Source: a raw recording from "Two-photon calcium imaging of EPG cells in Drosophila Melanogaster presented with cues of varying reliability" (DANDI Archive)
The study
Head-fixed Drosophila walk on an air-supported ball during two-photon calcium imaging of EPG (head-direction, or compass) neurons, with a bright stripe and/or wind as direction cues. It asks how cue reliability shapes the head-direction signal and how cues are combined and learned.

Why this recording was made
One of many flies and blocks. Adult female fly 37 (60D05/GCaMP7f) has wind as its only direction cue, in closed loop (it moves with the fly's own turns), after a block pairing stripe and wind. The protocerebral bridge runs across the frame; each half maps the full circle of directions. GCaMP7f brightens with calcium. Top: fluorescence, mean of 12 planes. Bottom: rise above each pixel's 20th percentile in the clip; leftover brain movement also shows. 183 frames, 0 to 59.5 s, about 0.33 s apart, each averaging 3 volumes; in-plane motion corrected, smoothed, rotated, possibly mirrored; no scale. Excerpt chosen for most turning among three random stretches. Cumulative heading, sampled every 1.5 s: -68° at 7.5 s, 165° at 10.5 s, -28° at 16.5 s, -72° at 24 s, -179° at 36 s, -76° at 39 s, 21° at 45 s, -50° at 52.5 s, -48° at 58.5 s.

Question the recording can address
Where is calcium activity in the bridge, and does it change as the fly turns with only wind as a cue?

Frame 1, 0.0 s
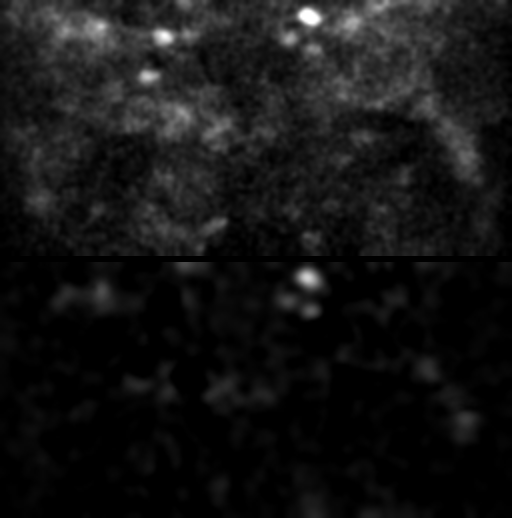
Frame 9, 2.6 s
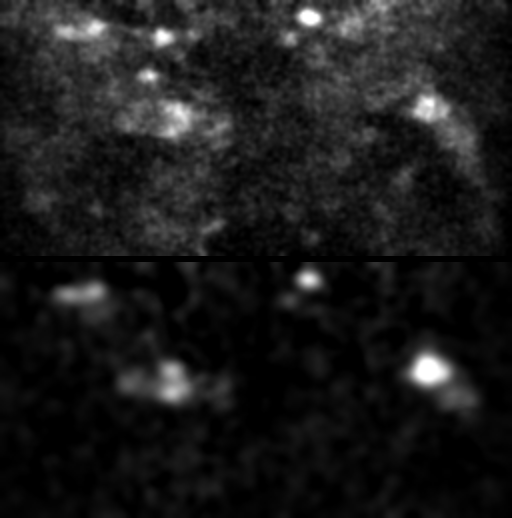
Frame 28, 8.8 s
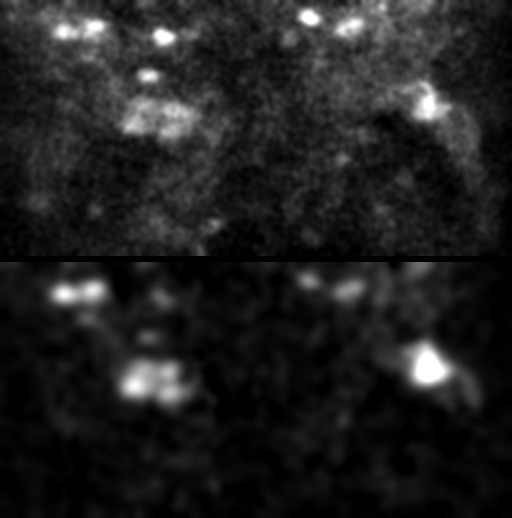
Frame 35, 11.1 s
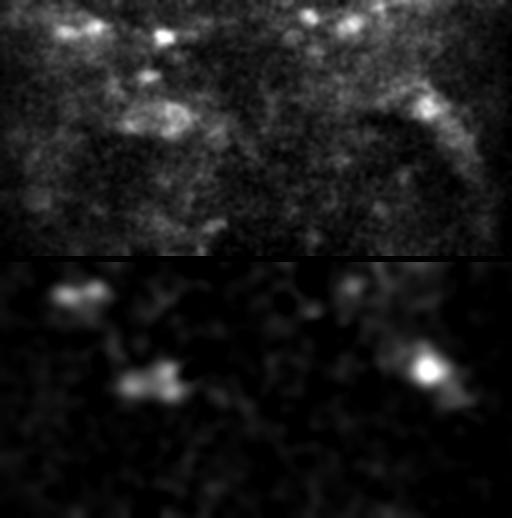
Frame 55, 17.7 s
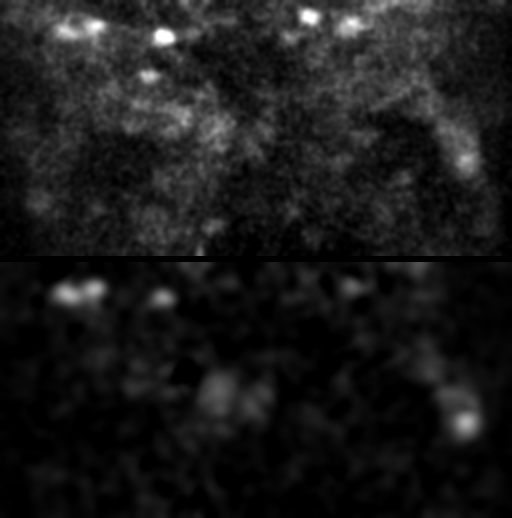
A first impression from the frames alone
The bump favours two sites about two glomeruli apart and leaves much of the map unused, although heading covers nearly a full circle. Frames: strong activity is mostly at one of two places, the lateral glomeruli with the opposite shoulder (2.6-17, 44-51 and 57-59 s) or the midline seam (18-43 and 53-55 s). Passages between them are brief. Heading spans -179° to 165°, and the lateral site is occupied at 21°, 41° and 165° alike, as if position saturates. The first notes say the unused glomeruli light up in this fly's stripe recording. Inference: with wind alone the map may be compressed or nearly bistable. A speculative cause is that wind reaches the compass from two antennae and so may offer two favoured directions instead of an even ring of anchors. Patchy leftover synaptic weights from the pairing block could do the same.

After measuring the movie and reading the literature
Fly compass stays put in two wind-only swings
In a one-minute recording of one fly with only wind as a guide, the compass signal stayed in about a quarter of its range and did not follow either of two large swings in recorded heading, while two of two other wind-only flies that made swings over 100 degrees showed a compass that moved with them.

First, the limits. This is one fly, one minute, with heading every 1.5 s. The tests that would name a cause (raw ball and nozzle traces, the rest of the block, one antenna fixed) could not be run. The check that I hoped would favour a folded map came out against it.

The compass is a ring of EPG neurons whose bump should move opposite to heading, degree for degree. The first reader saw it at two places and proposed that wind compresses the map into nearly two states.

What is seen. Phase has two peaks in both bridge halves: 81 of 183 frames lateral, 85 midline, 17 between, with an occupied trough. They persist when the large swings are removed. Half the glomeruli are nearly silent, yet bright in the same fly's stripe clip. The stripe clip is as confined, SD 30 against 29 deg, and weakly two-peaked.

Heading did not cover the circle evenly: 34 of 40 samples lie in a 155 deg sector. Dwell on a heading explains 14 of 18 midline samples but only 8 of 17 lateral ones. After 17 s the bump tracks heading (r -0.86, 26 samples); before, outside the first swing, it does not (r +0.25, 7 samples). So ordinary tracking is only part of the answer.

In 2 of 2 excursions the bump failed to follow: 233 deg of heading gave 21, and 119 gave 11 the wrong way for... the expected sign but a tenth of the size. Other wind flies did follow: 2 of 2 swings over 100 deg in fly 38 and 1 of 1, undershooting, in fly 31, whose bump visited the whole ring. A general two-state wind compass is not supported.

What is untested. A folded map fits numerically: 19 deg error against 58 for a rigid compass. But holding the last position does equally well in one swing and better in the other, similar lateral deflections occur at 3.3 and 4.9 s with no excursion, and a cosine also beats a rigid map in two wind flies without a fold. Slip, grooming, tracking faults and weak wind drive remain.

Could processing cause it? Rotation, the 12-plane mean and three-volume averaging cannot produce matched peaks in both halves, and in-plane shift stayed below 0.6 px. Axial movement is not excluded: one bright spot dimmed 17% in the first swing. Excerpting matters: the clip was picked for turning from three, and one minute may exaggerate the confinement.

The source paper, nearest of those opened, already reports that wind encodes heading better in some flies than others. What is left is a description of how one fly's tracking failed. Okubo 2020 could not be opened.

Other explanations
A. Folded or compressed wind map in this fly, about 8%. For: cosine map, cross-validated error 19.0 deg vs 58.5 rigid and 31.7 constant; fitted without the excursions it predicts them to 18 deg (25 at the longer lag) vs about 130 rigid and 30 constant; the real alignment beats 39 of 39 circular shifts (19.0 vs 25.3 at best). Against: post hoc, two events; holding the last position is about equal for event 1 (23.0 vs 22.4) and better for event 2 (8.5 vs 26.0); triangular fold and clamp, fitted without excursions, are no better than a constant (30-38 deg); the lateral out-and-back deflections near 9.2 and 16.0 s are not special, since the same peak search found others at 3.3 and 4.9 s without an excursion; cosine also does well in the confined stripe clip (8.4 vs 9.3 rigid) and beats rigid in wind flies 30 and 38, so a low cosine error is not diagnostic of a fold.

B. Two-antenna bistability, below 5%: intermediate phases are occupied, the lateral position ranges to -118, other wind flies move widely. No antenna test exists here. In its favour, two peaks persist without excursions and at wider smoothing.

C. Dead or unlabelled glomeruli, below 2%: bright in the stripe clip. Activity there was not zero: the left outermost rose to 0.80 and one inner right to 0.39 at 35-38.5 s, neighbours of the active site round the ring.

D. Heading, ball or tracker artefact in the excursions, about 30% (within 2). For: both return near their start. Against: held at 161-165 deg for 3 s; the nozzle is driven from the same tracker.

E. Axial motion or focus, below 7%, not excluded: one static-looking bright spot was 151 in the first excursion vs 183 overall, others 181 vs 185 and 127 vs 129. Dimming cannot easily move matching peaks in both halves.

F. Residual weights after pairing: untestable.

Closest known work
Nearest opened: PMC12321575, same dataset and protocol. Same: encoding accuracy with wind or stripe varies between flies, so a poorly tracking fly is expected. Left as new: only the description that in this one clip the failure falls in 2 of 2 large swings and in the first 17 s.
PMC7793622 (opened, passages): P-FN neurons encode airflow as two 45 deg bases, in contrast to the E-PG map; two favoured wind directions in another cell type.
PMC9360402 (opened, passages): hDeltaC wind tuning is fly-specific; other cell type.
PMC7507644 (Okubo 2020, wind-guided compass): could not be opened; content not checked, so novelty against it is unknown.
PMC5440168: search result only.

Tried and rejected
Absolute heading across blocks: impossible, each clip starts at an arbitrary zero. Fitted constant, rigid, clamped, cosine and fold maps; cosine was lowest only among maps fitted without excursions and on cross-validation at the shorter lag, and is matched or beaten by holding position; at the longer lag clamp equals it (18.7 vs 18.8). Out-and-back deflections as evidence for a fold: dropped after an unbiased peak search. Excursions as the cause of the two peaks: rejected, peaks persist without them. Dwell as the full explanation: rejected, 9 of 17 lateral samples lie at other headings. Okubo 2020 could not be opened.

